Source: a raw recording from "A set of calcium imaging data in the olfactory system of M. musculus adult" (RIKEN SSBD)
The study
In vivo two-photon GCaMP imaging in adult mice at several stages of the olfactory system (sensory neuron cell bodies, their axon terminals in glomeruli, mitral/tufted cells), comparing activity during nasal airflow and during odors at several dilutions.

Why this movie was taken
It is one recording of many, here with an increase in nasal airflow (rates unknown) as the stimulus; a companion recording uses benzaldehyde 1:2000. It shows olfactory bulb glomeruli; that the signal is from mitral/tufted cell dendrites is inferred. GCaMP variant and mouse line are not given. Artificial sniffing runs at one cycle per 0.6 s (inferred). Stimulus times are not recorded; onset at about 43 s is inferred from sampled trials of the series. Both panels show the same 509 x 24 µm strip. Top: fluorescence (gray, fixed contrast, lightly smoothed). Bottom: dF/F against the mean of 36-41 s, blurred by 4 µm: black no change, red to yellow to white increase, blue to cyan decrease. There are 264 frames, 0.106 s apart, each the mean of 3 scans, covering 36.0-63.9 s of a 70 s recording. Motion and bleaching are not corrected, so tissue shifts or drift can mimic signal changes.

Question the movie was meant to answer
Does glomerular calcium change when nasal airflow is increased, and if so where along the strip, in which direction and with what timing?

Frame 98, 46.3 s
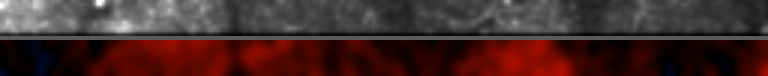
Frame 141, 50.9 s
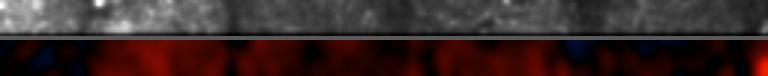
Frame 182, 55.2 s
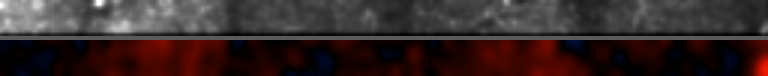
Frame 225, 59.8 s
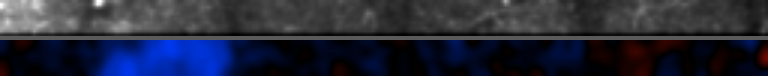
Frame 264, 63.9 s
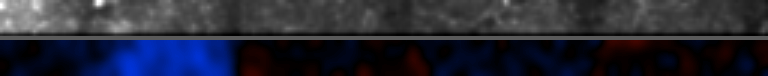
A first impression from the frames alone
Resting calcium in this glomerulus is far above its floor, suggesting tonic drive at rest. After about 56.0 s the tufts fall to about 23% below a baseline that already averaged sniff peaks and troughs. Resting troughs reached only about 6-8% below. Calcium must therefore have been held up at rest, between sniffs too, by ongoing drive such as sensory axon release, mechanosensory drive from ordinary sniff airflow, or intrinsic tuft activity. Other compartments sink only 2-4% or less, so tonic drive may differ between glomeruli and may limit how far each can signal a decrease. This is inference from one trial; bleaching is excluded by the outer bright neuropil, a focus change is not.

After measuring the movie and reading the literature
Resting glomerulus above its floor; tonic drive undecided
After a period of extra nasal airflow, one mouse glomerulus in one recording dropped about 15% below its resting brightness, so its resting calcium was above its floor, but the recording cannot decide whether steady drive or slowly fading sniff-by-sniff activity had held it up.

The tests that would settle this claim are missing: stopping the sniffs, recording the flow, knowing the sensor's decay, and repeating the airflow trial. None can be run on these files. The count is one glomerulus, in one of two trials.

What is seen. A mouse sniffing at a fixed artificial rhythm received extra airflow from about 43.5 s. One glomerulus brightened, adapted, and at about 56 s fell below its resting level. All 12 later sniff cycles lie below all 12 resting ones, -14% against 0. The reported 23% is a trough depth; the sustained fall is near 15%. The fall is abrupt and local, with at most 0.4 px of sideways shift. Its fine contrast had already dropped somewhat during flow, so a small focus part is not excluded. In the odor trial this glomerulus did not sink.

What follows. Resting calcium was above its floor, and since about 70% of the sniff rhythm survived even the lowered state was not the floor. Much of the fall looks sniff-coupled: its map within the glomerulus follows sniff modulation (r = 0.94). Along the strip the match is strong (r = -0.97) but mostly set by this glomerulus; outside it r is -0.54.

What does not follow is the step to steady drive between sniffs, but neither is it excluded. I tested whether rest and post-flow can share one floor with no steady drive. They can only if decay is about 0.55 s (CI 0.45-0.60); at 0.4 s or less some steady drive is needed. The fastest fall elsewhere limits decay to about 0.50-0.57 s for plausible floors, so the purely sniff-driven account survives only near its edge. During airflow the mean also rose with little change in rhythm. These results count against my first, stronger reading, and I put the two accounts near even. An earlier simulation I offered as support required all drive to vanish, which did not happen, and is withdrawn.

The claim that tonic drive differs between glomeruli is not shown. Small falls are not floors: compartment G3b sank 3-4% here but 8.5% in the odor trial, losing most of its rhythm.

The cause of the weaker drive (adaptation, inhibition, or less delivered flow) is untested. The likely source paper could not be read. Glomerulus-specific resting activity, partly airflow-driven and able to decrease, is already published (PMC13116878). What is left is one sniff-resolved example after an airflow step.

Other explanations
1. Steady drive between sniffs (sensory axons, external tufted cells, centrifugal input) partly withdrawn after airflow. For: points a-c above; ongoing basal drive is known in awake mice. Against: not required at decay constants of 0.5 s or more. About 0.45 as a contributor.
2. Lower delivered flow per sniff after the stimulus. For: amplitude point estimates fall 23-37% in L, G1, G2 and G3b, but only G1 and G3b exclude zero. Against: period unchanged; G3a and G4 amplitude does not fall. About 0.2 as a cause of the fall. It is a cause of reduced drive and does not decide steady versus sniff-locked.
3. Adaptation of sensory neurons, or inhibition in the bulb, as the cause of the fall. Not separable here from rival 2 or from each other.
4. Focus, drift or bleaching. Against: abrupt, local, partly recovering, shift at most 0.4 px. For: G1 fine contrast was already lower late in flow. About 0.07. The outer bright neuropil (L) is a poor control, since it too carries a weak sniff signal and sinks 1.6-2%.
5. 'Tonic drive differs between glomeruli.' Not shown: the shallow falls are not floors. G3b sinks 3-4% here but 8.5% in the odor trial, and the compartments that sink little also have little resting sniff modulation.

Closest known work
Nearest: PMC13116878 (opened, passages), Fink et al. 2026. Same: resting activity differs between glomeruli, is sustained by endogenous and airflow-evoked sensory-neuron firing and cholinergic input, falls on nostril plugging, and allows graded decreases. Differs: ratiometric Twitch-2B in awake mice, minutes to days, not sniff-resolved. Left as new: only a sniff-resolved undershoot after an airflow step, in one glomerulus and one trial.
PMC8059884 (opened, passages): suppressed mitral/tufted calcium nearly always comes with glutamate below baseline, read as less excitatory drive. Differs: odors and inhalations.
PMC6597857 (opened, passages): artificial inhalation, GCaMP6f; seeing suppression depends on baseline activity. Differs: single cells, 0.25 Hz.
PMC3578271 (opened, passages): odor-inhibited juxtaglomerular cells with background firing. Differs: cell class, odors.
PMC3027679 (not opened; abstract): nasal flow rate reshapes bulbar odor responses in rat.

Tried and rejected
Pulse simulation with no steady drive: withdrawn as support. It requires drive to vanish after flow, and its harmonic ratios (0.21-0.50) do not match the observed 0.09.
Decay from steep falls: gives only upper limits that shift with assumed floor, and large odor transients may decay differently from small sniff ones.
Fixing a floor: depends on decay. Mean-per-amplitude ratios for L and G2, and for G1 in the odor trial, have intervals too wide to use.
Could processing have made it? The frames are the whole file, but a 28 s excerpt of a 70 s recording, so nothing before 36 s or any earlier stimulus is visible, and the 36-41 s baseline may itself be drifting. Averaging 3 scans per 0.106 s frame trims a 0.6 s rhythm by about 5% (calculation) and cannot create a fall. The 4 um blur spreads G1 into its neighbours and raises spatial correlations, so neighbouring pixels are not independent. Map values come from inverting the colour scale, in pieces between its stated anchors; the gray panel shows the same fall.

